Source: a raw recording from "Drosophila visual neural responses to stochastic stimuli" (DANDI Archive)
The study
The authors alter ion channel expression in single cell types of the fly motion-detection circuit and ask how the timing of each input affects the speed tuning of motion detection. T4 cells, selective for moving light edges, receive excitation from Mi1 and Tm3 and inhibition from Mi4 and CT1.

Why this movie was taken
It is one of many recordings, made to measure the responses of individual cell types with and without manipulation; control Tm3 flies were also recorded. This living female carries RNAi against the potassium channel slowpoke in Tm3. One panel shows two-photon fluorescence (930 nm excitation) of Tm3 axons in the optic lobe with GCaMP6f, brighter when calcium rises. The clip is an arbitrary excerpt (raw frames 2897-3676 of 11577), 0 to 59.69 s, 195 frames, each averaging 4 raw frames (about 0.31 s at the stated 13 Hz; the series header says 3 Hz, taken as an error). Averaging hides faster changes. Visual stimuli were used in the session, but those during this clip are not stored. Horizontal stripes or uniform flicker are probably stray stimulus light. Stored frames appear already motion-corrected, so jumps or black margins may occur. Contrast is fixed; scale is not recorded; orientation may be rotated or mirrored.

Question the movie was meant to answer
How does calcium in Tm3 axons vary over time during visual stimulation when slowpoke is targeted by RNAi, and where in the field?

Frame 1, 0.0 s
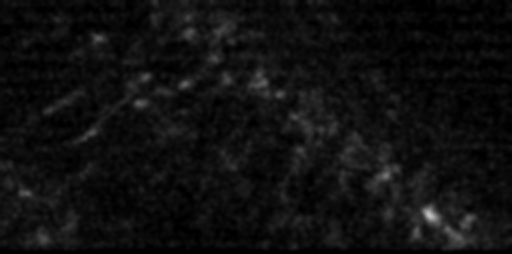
Tm3 neurons carry signals about brightening through the fly's medulla. Each cell collects input in the outer medulla, mainly from the lamina neuron L1, and sends an axon inward to the T4 dendrites in layer M10 and on to the lobula. L1's glutamate is inhibitory, so Tm3 is thought to depolarise when light increases and L1 releases less of it. Other inputs must share the work, because Tm3 keeps its responses to brightening when its own glutamate-gated chloride channel is knocked down (PMC6845231). Calcium then enters Tm3's terminals and drives acetylcholine release, which excites T4. Slowpoke, a BK-type potassium channel opened by calcium and depolarisation, normally helps repolarise a cell. Its knockdown in Tm3 could therefore enlarge or prolong calcium responses, although compensation by other channels could mask this. This clip has no control for comparison.

At this moment calcium appears low in most of the labelled axons. GCaMP6f picks out thin neurites leading to an arc of small swellings, probably presynaptic varicosities of neighbouring columns within one layer, and most of them are barely above background. One compact terminal at the far end of the arc is clearly brighter, with a weaker cluster beside it. It may hold more calcium, but more indicator or a better position in the focal plane would look the same in a single frame. Changes over time will have to separate these.

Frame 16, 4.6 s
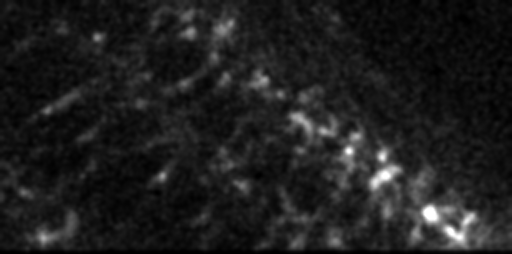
Calcium in the Tm3 terminals first falls and then climbs steeply, as expected if their drive from the lamina is changing with the light. The terminal that stood out at the start fades within the first second or so and stays dim to 2.5 s, so its brightness was not simply a matter of indicator level. From 2.8 s GCaMP6f climbs in steps, with peaks at 3.1, 4.0 and 4.6 s and brief dips between them, and by 4.6 s many varicosities along that half of the arc are far brighter. The rise fits a shared depolarisation opening calcium channels in several columns. The stripes of stray light fade at 2.8 s, just as calcium begins to rise, and the background then starts to fluctuate, so a change in the display is the probable trigger.

The opposite half of the arc gains much less, so either its columns were driven weakly or they lie less well in focus. A neurite clear at 0 s has faded while swellings away from the arc have appeared, so a small focal shift may contribute. Whether slowpoke loss enlarges this rise cannot be judged here.

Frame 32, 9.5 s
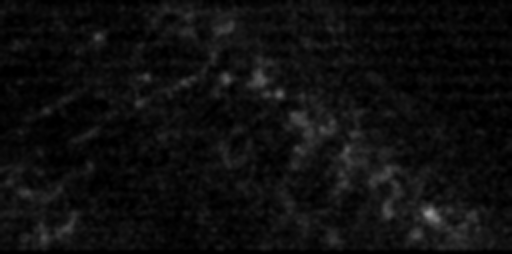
Tm3 terminals stay loaded with calcium, dip briefly, refill and then empty, so the earlier rise opened a sustained active period rather than a single pulse. GCaMP6f in the mid-arc climbs to 6.5–6.8 s, drops at 7.1 s, peaks at 8.0 s and is near its lowest at 9.5 s. The same varicosities brighten again in the same shapes at 8.0 s, which favours calcium over focal drift. The faint background light is dark at 7.1 s and brighter at 8.0 s, as expected if these cells follow light increments, but its swings are far too small to account for the terminals' changes.

The columns do not empty together. The branched far-end terminal halves between 8.0 and 8.6 s, while its compact neighbour stays bright to 8.9 s, when the opposite half of the arc and an isolated swelling briefly brighten. Drive or clearance therefore probably differs between columns. The stripes return at 7.7 s, about a second before the main fall, so the display changed first. Tm3 then probably lost its excitatory drive, and pumps cleared the calcium. Slowpoke RNAi clearly does not prevent calcium from falling within about a second; other potassium channels or incomplete knockdown could explain that.

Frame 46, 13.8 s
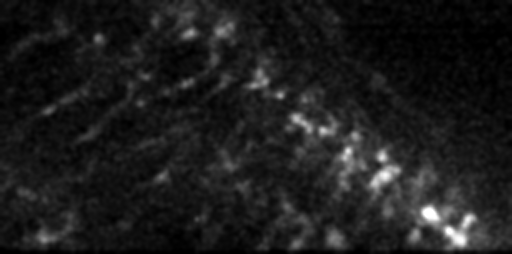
Tm3 terminals stay quiet for about three seconds and then load with calcium in two steps. GCaMP6f sinks a little further after 9.5 s and lies near its floor to 12.3 s, when even the bright far-end terminal has dimmed, probably because excitatory drive is weak and pumps have cleared the calcium. The background light is steady throughout this quiet period, so the lack of changing light, rather than darkness, may be what leaves Tm3 inactive. Slowpoke knockdown does not hold calcium high here.

A first rise at 12.6–12.9 s roughly doubles the far-end signal and also lifts the mid-arc, thin neurites and swellings away from the arc. It collapses at 13.2 s as the background darkens, and a larger surge fills the arc by 13.8 s, most strongly at the far end. The same varicosities return in place, which favours calcium entry over a large focal shift. The stripes weaken at 12.6 s, together with the first rise, so a change in the display probably drives it.

Because the neurites brighten with the terminals, depolarisation could admit calcium along the axons, although part of their smaller gain is background light.

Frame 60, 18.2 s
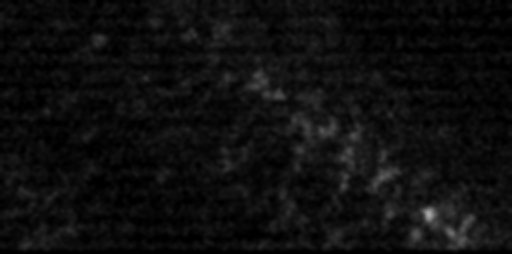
Tm3 terminals fill and partly empty twice more before clearing their calcium, so this active period is a series of swings rather than a steady load. GCaMP6f dims to 14.5–14.8 s, recovers at 15.1–15.7 s to nearly its 13.8 s level at the far end, dims again at 16.0–16.3 s, and climbs to a last peak at 17.2–17.5 s. Terminals along the arc take part in each swing with their shapes preserved, as repeated volleys of lamina drive would produce. The dark background at 16.0 s and brighter background through the final climb fit Tm3's preference for light increments, although the match is not exact.

Between 17.5 and 18.2 s the varicosities dim together in place, which argues against a large focal shift. Falling excitation would close calcium channels and let pumps clear the calcium, still within a second despite slowpoke RNAi. The stripes return at 17.8 s as the fall begins, strengthening the link to a display change; the small drop in background accounts for little of the loss. Thin neurites rise and fall with the terminals at 17.5 s, so the final depolarisation probably reached the axons too.

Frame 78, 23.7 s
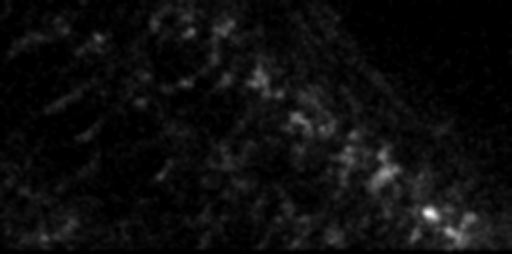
Tm3 terminals largely clear their calcium, then begin to reload together, repeating the quiet-then-surge cycle seen near 13 s. After 18.2 s, GCaMP6f declines slowly at the far end and stays near its floor elsewhere, to a low at 21.8 s that includes the bright far-end terminal. At 22.8 s, about ten seconds after the previous onset, varicosities across the arc, thin neurites and swellings away from it brighten in their earlier positions, so depolarisation probably admits calcium along axons in many columns.

This first rise is again brief. The signal drops at 23.1 s, and by 23.7 s the neurites and most varicosities have eased while the compact far-end terminal is brighter than at 22.8 s. The background has darkened sharply, which exaggerates the easing of faint structures but cannot explain that terminal's gain; stronger local drive or slower clearance could.

The stripes weaken at 22.8 s with the rise, again linking it to the display. The background light is about as bright on average with stripes as without them, but it fluctuates only when they are weak. Tm3 is therefore probably driven by changing light and rests under steady light.

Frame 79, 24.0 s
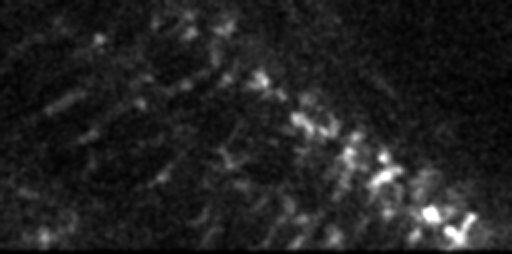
Tm3 terminals show sharply higher GCaMP6f within one 0.3 s step, consistent with a shared depolarisation opening calcium channels across neighbouring columns. GCaMP6f can rise this fast. The signal roughly doubles in the branched far-end terminal, the elongated varicosity next along and the mid-arc, and the compact far-end terminal now saturates the display, hiding its true peak.

The background light jumps at the same moment from one of its darkest levels to one of its brightest. That gain is far too small to explain the terminals' increase, but a step from dark to light is just what should reduce L1's inhibition of Tm3 and let it depolarise. The easing at 23.7 s, during the dark moment, was then probably a real pause in drive that made faint structures look weaker still.

The varicosities keep their positions and shapes, so movement or refocusing need not account for much of the jump. The opposite half of the arc gains less in absolute terms, as in earlier cycles, but also nearly doubles, so its columns probably share the drive. Much of the smaller gain in thin neurites is background light.

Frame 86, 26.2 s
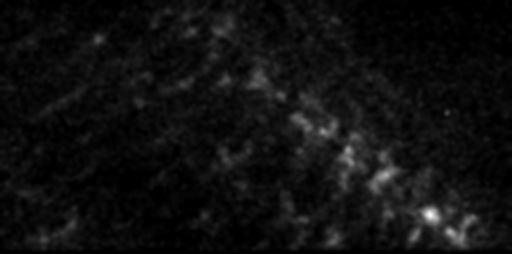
Tm3 terminals reach the peak of this cycle at 24.3 s, dip, refill and then lose much of their calcium. At the peak GCaMP6f brightens along the whole arc, including the half that had lagged, and neurites and an isolated swelling away from the arc roughly double. Strong drive therefore probably reached most of the columns in view. The peak comes one step after a particularly bright moment of background light and outlasts it, as a response to a light increment would.

The signal drops by 24.6 s and reaches a low at 24.9 s. Terminals in the brighter half then regain most of their load by 25.2 s, while the neurites and weaker half recover only slightly. The brighter half stays loaded to 25.8 s, probably because renewed depolarisation there nearly balances calcium removal.

By 26.2 s varicosities dim together in place, favouring calcium clearance after drive falls over a large focal shift. The background darkens slightly too, but this accounts for little of the loss. The far-end terminal stays brightest, but it had saturated the display, so its decay cannot be compared with its neighbours', nor slowpoke's effect judged.

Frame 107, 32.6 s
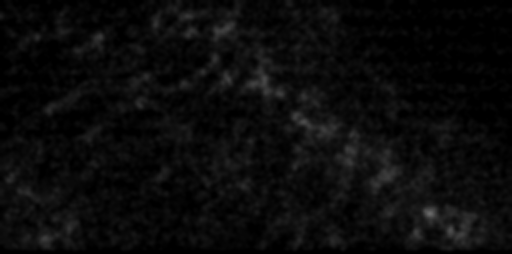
Tm3 terminals load with calcium once more, empty quickly, show one small afterswing and then stay near their floor. By 26.8 s GCaMP6f has rebounded along the arc, and it stays high at the far end to 28.0 s. The loss at 26.2 s was therefore a dip within an active period, not its end.

Between 28.0 and 28.6 s the compact terminal, its branched neighbour and the mid-arc all drop steeply in place, as expected once excitation stops and pumps clear the calcium. The stripes return at 27.7 s, just before this fall, so the display changed first. A weaker rise follows at 28.9–29.2 s, mainly in the compact far-end terminal, the elongated varicosity and the mid-arc, with little in the branched neighbour. This could be a rebound or a late, uneven input. The later fading to 30.2 s follows this second rise, so it does not show calcium lingering from the first, and gives no sign of slow clearance from lost BK current.

From 30.2 to 32.6 s the arc stays low apart from a slight flicker near 32.3 s. The stripes have faded again at 32.6 s, with the terminals still empty.

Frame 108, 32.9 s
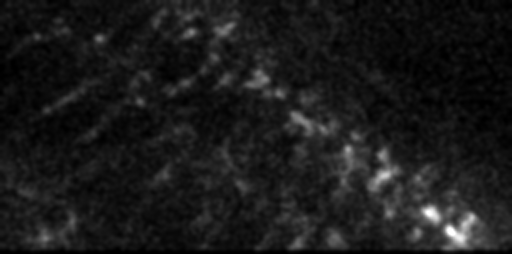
Tm3 terminals reload with calcium abruptly after their quiet period, most strongly in the half of the arc that has responded most in every cycle. Within one 0.3 s step, the far-end terminal and its branched neighbour go from dim to saturating the display, and the elongated varicosity next along brightens about threefold. A shared depolarisation opening calcium channels across several columns would explain this.

The weaker half and the thin neurites brighten in the same step but gain less, so the columns start together and differ mainly in size. Background light rises from a dark moment at the same time; this explains much of the neurites' gain but far too little of the far-end gain. A step from dark to brighter light would relieve Tm3 of L1's inhibition, which fits the timing.

The stripes had already weakened one step earlier, about ten seconds after the previous onset, so calcium again rises just after the display changes. The quick reload shows that the quiet period had not left these terminals unable to respond; slowpoke's contribution remains unresolved.

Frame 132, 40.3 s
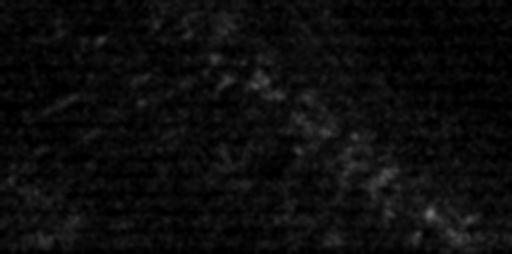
Tm3 terminals reach a peak, partly clear their calcium, reload in a more local pattern and then empty to one of the lowest levels so far. GCaMP6f peaks at 33.2–33.5 s, declines to a partial low that lasts from 35.1 to 36.0 s, and rebounds from 36.3 s along the half of the arc that usually responds most, with the far-end terminal saturating the display again.

At 37.2–38.2 s mid-arc varicosities brighten beyond their level at 33 s and stay high, while the branched far-end terminal falls after 37.2 s and the weaker half and several swellings stay below theirs. The branched terminal also emptied first near 8.5 s. This qualifies a picture of identical drive in all columns: neighbouring columns probably received different input, as a spatially patterned stimulus would give, or clear calcium at different rates.

Between 38.2 and 39.1 s the varicosities dim together in place, and after a slight rise at 39.7 s even the far-end terminal is weak by 40.3 s. Reduced excitation would let pumps clear calcium within about a second despite slowpoke RNAi. Stripes reappear at 37.8 s while calcium is still high, so they mark a display change that the fall follows. Background changes little during the loss.

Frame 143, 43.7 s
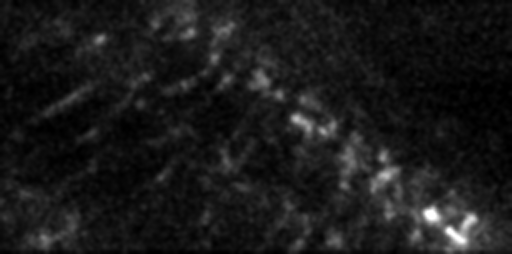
Tm3 terminals stay nearly empty of calcium for about two seconds, then load again across the arc in two steps. Through 42.5 s GCaMP6f remains low. Only the compact far-end terminal brightens modestly at 41.5 s, without its branched neighbour, and it fades by 41.8 s; this could be brief local calcium entry or slight movement.

At 42.8 s calcium rises in many columns at once, together with the thin neurites and the swellings away from the arc. It falls back at 43.1 s, when the background light is the darkest of the clip so far, and then climbs to a larger level by 43.7 s, when both far-end terminals saturate the display. A brief rise, a dip and a stronger surge also opened the cycles at 12.6 and 22.8 s. The dip during darkness and the recovery as light returns fit a cell driven by light increments, since the background drop alone is too small to explain the terminals' loss.

Thin neurites and the isolated swelling gain most of their brightness at 42.8 s, while terminals keep climbing, probably because release sites admit more calcium. The stripes fade with the first rise at 42.8 s, and slowpoke's role remains unresolved.

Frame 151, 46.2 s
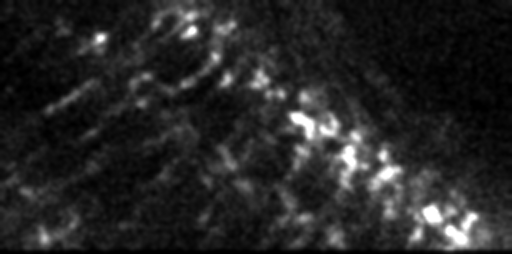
Tm3 terminals lose part of their calcium and then reload in steps, ending with strong filling of the mid-arc columns. GCaMP6f falls to a low near 44.3 s, when the branched far-end terminal is weak and its compact neighbour only moderately bright. No stripes accompany this dip; instead the background light is dark at 44.3–44.6 s, so drive from the lamina probably slackened because the flickering light briefly dimmed.

Terminals at the far end and in the mid-arc rise together from 44.6 to 45.2 s, waver at 45.5 s, and are higher again at 45.8 s. At 46.2 s the mid-arc varicosities jump until several reach the display limit. The weaker half rises by about half, and thin neurites and an isolated swelling away from the arc more than double, as at the peak at 24.3 s. In both cases the peak comes one step after an exceptionally bright moment of background light, which fits strong shared depolarisation after a light increment.

The final jump is proportionally larger in the mid-arc than at the far end, but saturation hides further gains there, so this does not show that the mid-arc lags. Outlines and positions are preserved, so refocusing is not needed to explain the jump.

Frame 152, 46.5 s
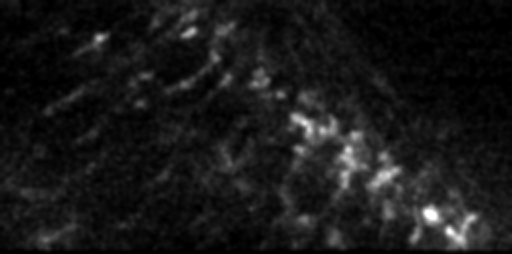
Tm3 terminals midway along the arc drop from the display limit to a moderate level within one 0.3 s step, so their strong filling at 46.2 s was brief. They return to about their level at 45.8 s, not to rest, so the active period continues. The varicosities keep their places and shapes. This fits the end of one strong volley of excitation, with calcium channels closing and pumps clearing the extra load as fast as GCaMP6f can easily follow.

Thin neurites, the weaker half and swellings away from the arc dim in the same step, having also jumped at 46.2 s, so the loss was probably shared across most columns in view. The background darkens slightly too; this contributes to the loss in the faint structures but explains little of it in the terminals. A small focal shift cannot be excluded, but the preserved outlines make it an unlikely main cause.

The compact far-end terminal still saturates the display at its centre, although it dims overall, and its branched neighbour loses about a third of its signal. The far end therefore takes part in the fall, and saturation hides how much.

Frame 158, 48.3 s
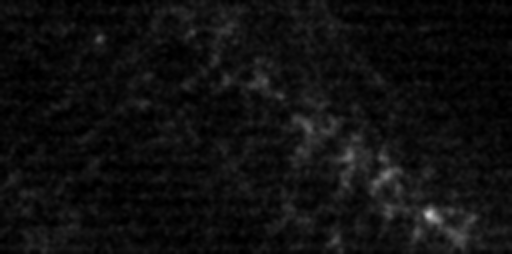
Tm3 terminals hold a substantial calcium load for about another second, then lose most of it together. GCaMP6f wavers, with a rise at 46.8 s, a dip at 47.1 s and a strong rebound at 47.4 s. The mid-arc regains much of its signal at 47.4 s, so the loss at 46.5 s was one swing within an active period rather than its end. Background light is brighter at 47.4 s, as if another light increment renewed the drive, but its change is much smaller than that in the terminals.

Between 47.7 and 48.0 s varicosities along the whole arc dim sharply in their existing shapes, and fade further by 48.3 s. This favours a shared loss of excitation, with pumps clearing calcium despite slowpoke RNAi. The compact far-end terminal remains brightest but no longer saturates, while its branched neighbour nearly disappears, so uneven calcium load or clearance is likely there.

The stripes begin to return at 47.7 s, just before the fall, and the background then stops fluctuating, again placing a display change first. Background drops only slightly, so nearly all of the dimming in the terminals probably reflects calcium.

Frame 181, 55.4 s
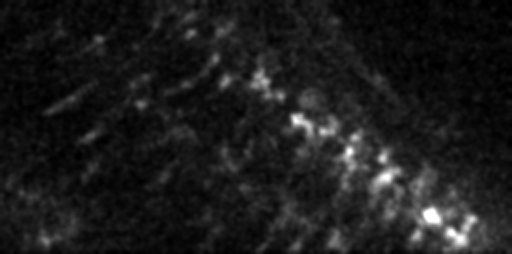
Tm3 terminals run down to one of their lowest calcium levels, then reload in two waves. GCaMP6f fades through 51.7 s and stays low to 52.6 s, when even the compact far-end terminal is dim, so excitatory drive is probably weak under the steady, striped light.

The first wave begins at the far end at 52.9 s and is at its height along the arc by 53.5 s, when the compact terminal saturates the display. The elongated and mid-arc varicosities and the weaker half brighten in place by then, within about half a second of the far end, so the columns start nearly together. GCaMP6f eases to 54.8 s, then a second wave to 55.4 s takes the mid-arc and the weaker half well beyond the first.

The far end is almost as bright in the first wave as in the second, while the mid-arc roughly doubles its gain. Saturation exaggerates that contrast for the compact terminal, but the branched neighbour shows it too, so the two waves probably delivered different relative drive to these columns.

The stripes fade at 52.9 s as calcium starts to rise, about ten seconds after the previous onset, again linking the surge to the display.

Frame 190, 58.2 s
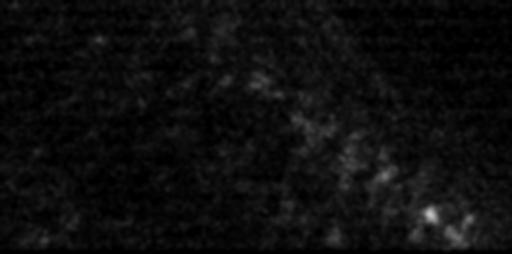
Tm3 terminals hold their calcium load for about a second, ease to a lower plateau and then empty rapidly along the whole arc. GCaMP6f stays high to 56.3 s, with a slight dip at 55.7 s, and thin neurites and swellings away from the arc also brighten at 56.3 s, so drive probably still reaches many columns. From 56.6 s varicosities fade in place to a plateau at 56.9–57.5 s, then drop steeply, and by 58.2 s most are faint.

The plateau suggests that weaker drive continues and calcium entry partly balances removal. The final loss, completed within about 0.7 s, fits an end of excitation with pumps outpacing calcium entry. It is about as fast as the fall at 48 s, so slowpoke RNAi does not visibly slow clearance from one cycle to the next, though its effect needs a control.

The compact far-end terminal is still bright at 57.8 s and dims clearly only by 58.2 s. Being last to fade fits brighter indicator or a larger calcium load there as well as different timing, and saturation hides its early decline. The stripes return at 57.8 s, during the steep fall, while background changes too little to explain it.

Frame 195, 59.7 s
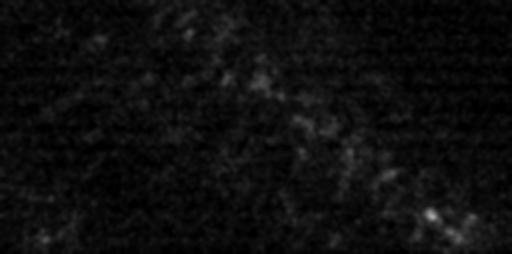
Tm3 terminals stay at a low calcium level, ending the clip in another of the quiet periods that separated earlier surges. GCaMP6f barely changes along most of the arc after the fall at 58.2 s. The elongated varicosity near the far end dims slightly, and the compact far-end terminal declines a little, unevenly, so most of the calcium had already been cleared. Excitatory drive is probably weak: the stripes persist and the background light is steady, as in the other quiet periods, so Tm3 seems to lack the changing light that accompanies its surges.

The far-end terminal remains brightest while its neighbours are near background, but it was dimmer still in earlier lows. It may therefore combine brighter indicator with some calcium left to clear. Brief changes in thin neurites and the ring-shaped profile are no larger than frame-to-frame flicker. Across the clip, calcium repeatedly fell after rising despite slowpoke RNAi; whether the knockdown altered its size or timing needs controls and stimulus records.

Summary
Tm3 neurons relay brightening to T4. When light rises, L1 releases less inhibitory glutamate, Tm3 depolarises with help from other inputs, and calcium entering its terminals triggers acetylcholine release. In this clip, GCaMP6f shows calcium in an arc of varicosities, probably terminals of neighbouring columns, filling and emptying on a regular ten-second cycle. Active periods of five to six seconds begin near 2.8, 12.6, 22.8, 32.9, 42.8 and 52.9 s, each with several dips and rebounds, and end near 9, 18, 28, 38, 48 and 58 s. Between them calcium lies near its floor. The background light fluctuates during active periods and is steady and striped, with a similar mean, during quiet ones. Changing light, reaching Tm3 through the lamina, is therefore the probable cause. Varicosities changed in place, so calcium rather than movement explains most of this. One half of the arc responded most, but columns usually began within a fraction of a second of each other. Despite slowpoke RNAi, terminals repeatedly cleared calcium, mostly within about a second.

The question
The movie answers this partly. Tm3 calcium alternates between active and quiet periods, strongest in the half of the arc that includes the far-end terminals and weaker in the opposite half, thin neurites and swellings elsewhere. Compare the lows at 0.0, 18.2 and 59.7 s with the active frames at 24.0 and 32.9 s, strongest at the far end, and 46.2 s, when mid-arc terminals are also strong. Saturation hides far-end peaks, and background flicker blurs the faint structures. Stimulus times are not stored, so responses cannot be matched exactly to light. Two other slowpoke RNAi flies and one control fly show a similar ten-second alternation, so the alternation is not a product of the knockdown. Bulk signal at the end of active periods fell from 80% to 20% in about 0.4–0.9 s here and 0.4–1.3 s in that control, which shows no obvious slowing. Two other control recordings lacked this regular pattern, so too few comparable flies are available to assign any feature to slowpoke loss, or to exclude one. Averaging also hides faster kinetics.

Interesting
1. Tm3 surges recur every ten seconds, as the stray-light stripes fade, and the final falls usually begin within about a second after the stripes return. The timing is nearly certain, and it favours stimulus epochs over an internal rhythm. Tm3 may respond to changing contrast and rest under steady light of similar mean brightness. Test: align calcium with stimulus logs and vary contrast and mean brightness independently.

2. Within active periods, calcium tends to dip when the background light is dark, notably at 7.1, 13.2 and 43.1 s, and the two field-wide peaks at 24.3 and 46.2 s each follow an exceptionally bright moment by one frame. This fits a cell driven by light increments. The association is moderate, because stray light also adds to the image. Test: record the display with a photodiode and fit each terminal's temporal filter, in control and RNAi flies, at a faster imaging rate.

3. Columns start together but do not behave identically. The branched far-end terminal emptied before its neighbours near 8.5 and 38 s, and mid-arc terminals gained most in the second wave near 55 s. Columns may see different parts of the stimulus or clear calcium at different rates. Confidence is moderate. Test: map receptive fields and normalise to a calcium-independent red marker.

